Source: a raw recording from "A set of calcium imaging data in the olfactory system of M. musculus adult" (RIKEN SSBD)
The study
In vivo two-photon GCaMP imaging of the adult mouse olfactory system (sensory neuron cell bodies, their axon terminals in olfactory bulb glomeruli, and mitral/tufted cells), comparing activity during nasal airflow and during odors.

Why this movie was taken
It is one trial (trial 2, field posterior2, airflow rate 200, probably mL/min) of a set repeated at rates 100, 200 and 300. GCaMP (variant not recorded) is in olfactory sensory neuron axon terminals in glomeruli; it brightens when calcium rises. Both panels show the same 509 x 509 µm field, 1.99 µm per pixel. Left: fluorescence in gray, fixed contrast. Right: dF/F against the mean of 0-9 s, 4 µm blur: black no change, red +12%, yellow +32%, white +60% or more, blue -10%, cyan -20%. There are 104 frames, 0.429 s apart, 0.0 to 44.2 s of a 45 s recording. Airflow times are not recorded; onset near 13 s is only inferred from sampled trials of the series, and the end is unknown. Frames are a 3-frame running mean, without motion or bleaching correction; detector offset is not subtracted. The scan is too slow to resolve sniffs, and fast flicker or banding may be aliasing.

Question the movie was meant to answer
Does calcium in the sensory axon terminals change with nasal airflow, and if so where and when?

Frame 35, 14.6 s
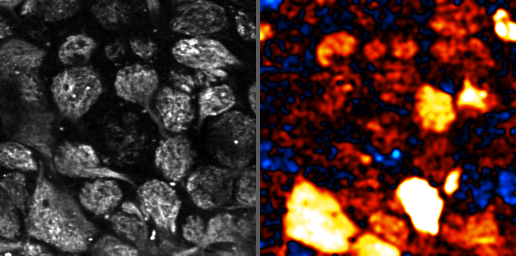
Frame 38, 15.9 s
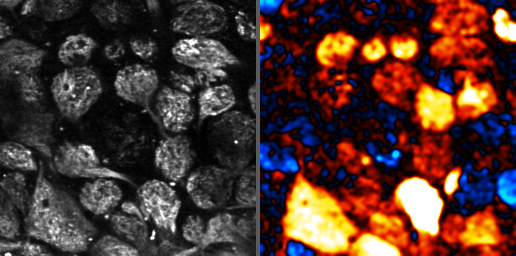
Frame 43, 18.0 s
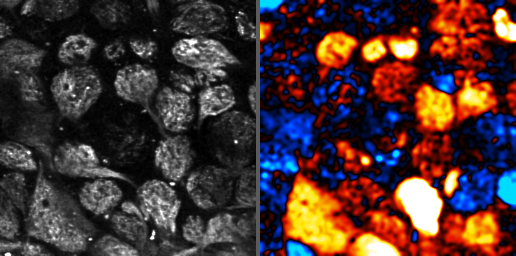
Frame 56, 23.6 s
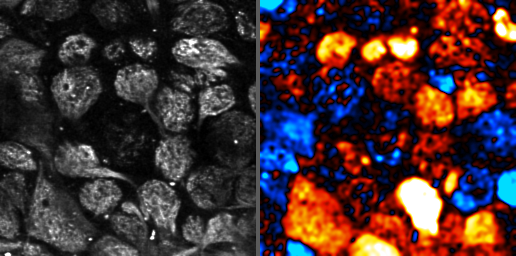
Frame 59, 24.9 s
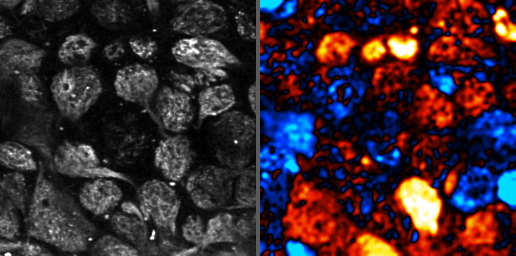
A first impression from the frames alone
Suppressed glomeruli recover in two speeds. All fall during the response, but release differs sharply. The glomerulus below the dim patch crosses baseline by 26.2 s and overshoots, and the lower-corner one has lost most of its dip by about 27.5 s. The edge glomerulus and dim patch need 10 to 20 s. One shared inhibitory signal would not easily do this. An alternative the notes omit is that clean airflow washes away ambient odorants that tonically drive some receptors. Recovery would then depend on how quickly each ligand returns, and on receptor sensitivity.

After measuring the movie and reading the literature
Silenced smell inputs recover at different speeds
In one imaged field of a mouse's olfactory bulb, calcium in several groups of smell-nerve endings falls during an airflow trial and returns at different, repeatable speeds, and one group climbs above its starting level in five of six trials; the cause was not tested.

What is missing comes first: no drug, scented-air, cell-body or no-flow test exists here, stimulus times are unknown, and all six trials show one field. The cause is therefore untested.

What is seen: air driven through the nose excites many sensory-terminal glomeruli, but others go dark. All 8 suppressed glomeruli that I measured, including the five named, fall by more than 3 baseline SD in 6 of 6 trials. In the main movie the named five lose 16-44 %. The strongest responder starts to fall at 23.6-24.0 s in all trials, taken as the end of airflow.

Recovery differs, but not as two speeds. Trial-averaged constants of 7 plainly recovering glomeruli run from 2.3 to 6.1 s without a clear gap. Differences repeat (Friedman p=1.1e-4, and 1.4e-3 without the slow edge glomerulus), although three middle ones cannot be ordered (p=0.09). The edge glomerulus is slow as described. The dim patch is 80 % back in 6.5 s and at baseline in 9.9 s; the lower corner was only about half back at the time stated.

The glomerulus below the dim patch crosses baseline at 26.2 s, as the reader saw, and rises above it in 5 of 6 trials: +44 % at rate 100, +21 to +26 % at 200, +8 % and no rise at 300. The rise starts later at higher rates while the bright responder falls at the same time. Against a rate effect: its pre-flow brightness grows across the same trials and predicts the rise almost as well (rho -0.90 against -0.93), with one rate-100 trial and unknown order. One pair matched in brightness still differs (21 and 8 %).

Could processing make this? The running mean blurs by about 0.4 s, unsubtracted offset leaves half-times unchanged, drift is at most 0.3 pixel, and field position does not order recovery. A focus change cannot be measured but would hardly give glomerulus-bounded changes of opposite sign.

The reader is right that one uniform inhibitory signal is a poor account, but a shared signal with unequal gain is not excluded. Receptor-specific loss and return of tonic drive is my preferred account, at 0.45. Odorant washout is weaker: PMC13116878 saw no significant clean-air change, and rising above the start needs something added.

The nearest paper opened, PMC6768483, reports dorsal flow suppression and lateral post-stimulus sensory activation. New beyond it are recovery times per glomerulus and one suppressed-then-raised glomerulus. The likely source, Iwata 2017, was not read, and its Figure 1D may show this field. I rate it a new case of a known kind.

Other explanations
(1) Presynaptic GABA-B/D2 inhibition with different gain per glomerulus. For: suppression accompanies strong excitation. Against: different recovery constants and a rise above baseline need extra assumptions; inhibition is said to be largely intraglomerular (PMC7335155). A shared signal with unequal gain is not excluded. About 0.25.
(2) Flow carries odorants acting as inverse agonists or antagonists, with ligand-specific unbinding. For: odour-evoked inhibition of sensory neurons is reported (PMC7335155). Against: flow is nominally odour-free, composition unknown. About 0.15.
(3) For the rise only: mechanical off-excitation or a different flow pattern after offset. For: the triangular responder rebounds too (6 of 6). Against: the rise is still +11 to +16 % in the last 4 s in four trials. About 0.3 for that glomerulus.
(4) Moving baseline: the below-patch glomerulus starts brighter (68 to 97 units) in the trials with less rise, while its peak stays at 95-110. It explains part of the dF/F trend; the on-to-peak swing also shrinks but is equally correlated with baseline.
(5) Indicator clearance with different resting calcium: may add to the grading, yet the half-times (3.0-5.6 s) are all longer than the bright responder's 1.7 s. Fall and rise of a nonlinear indicator need not match, so this stays open.
(6) Focus, drift, bleaching or neuropil bleed: about 0.05.

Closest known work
Nearest: PMC6768483 (opened). OMP-GCaMP6f sensory input; mild suppression in dorsal bulb with flow/pressure change, and lateral-bulb glomeruli active after odour removal, attributed to vacuum/airflow. Differs: wide-field, freely breathing, post-odour activity not seen in dorsal bulb in its odour trials. Left as new relative to it: per-glomerulus recovery times, and one glomerulus that is first suppressed and then rises above baseline.
PMC13116878 (opened): stable basal glomerular calcium map, fed by airflow-evoked firing and little by ambient odour; no significant clean-air effect at 300 mL/min. Same: tonic basal state. Differs: slow states, Twitch-2B, no recovery kinetics. Weighs against washout.
PMC7335155 (opened): antagonism and inhibitory responses in sensory terminals and cell bodies; odours, no flow offset.
PMC13066794 (opened): mitral/tufted responses after odour end, anticorrelated with those during it, including rebound after suppression; output cells. It says pure OFF responses are seldom observed in receptor-neuron input (antennal lobe).
PMC12506969 (opened): airflow discrimination and bulb inhibition; no sensory-terminal recovery found in the passages read.
PMC9352350 (opened): passages read do not cover this.
PMC6596515: tried, not open. Inagaki 2020: known only through citations.

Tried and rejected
Two discrete recovery classes: not supported. Order by distance from field edge: rejected. In-plane drift, repeated frames and clipping as cause: rejected. Edge glomerulus alone driving the Friedman result: rejected, p=1.4e-3 without it, but three middle glomeruli are unresolved, p=0.09. My earlier idea that the range just surrounds the bright-responder decay: withdrawn, half-times are all longer. Rate dependence independent of baseline: could not be separated. Single-trial fits of weak dips were noisy and replaced by trial averages. Focus cannot be measured in one plane. Processing: the 3-frame mean blurs times by about 0.4 s and cannot make differences of seconds; unsubtracted detector offset scales dF/F but not half-times; the left panel was converted back from 8-bit gamma 0.8; trial averaging could smooth two classes only if they varied between trials. 300_2 was not opened (limit of 5).

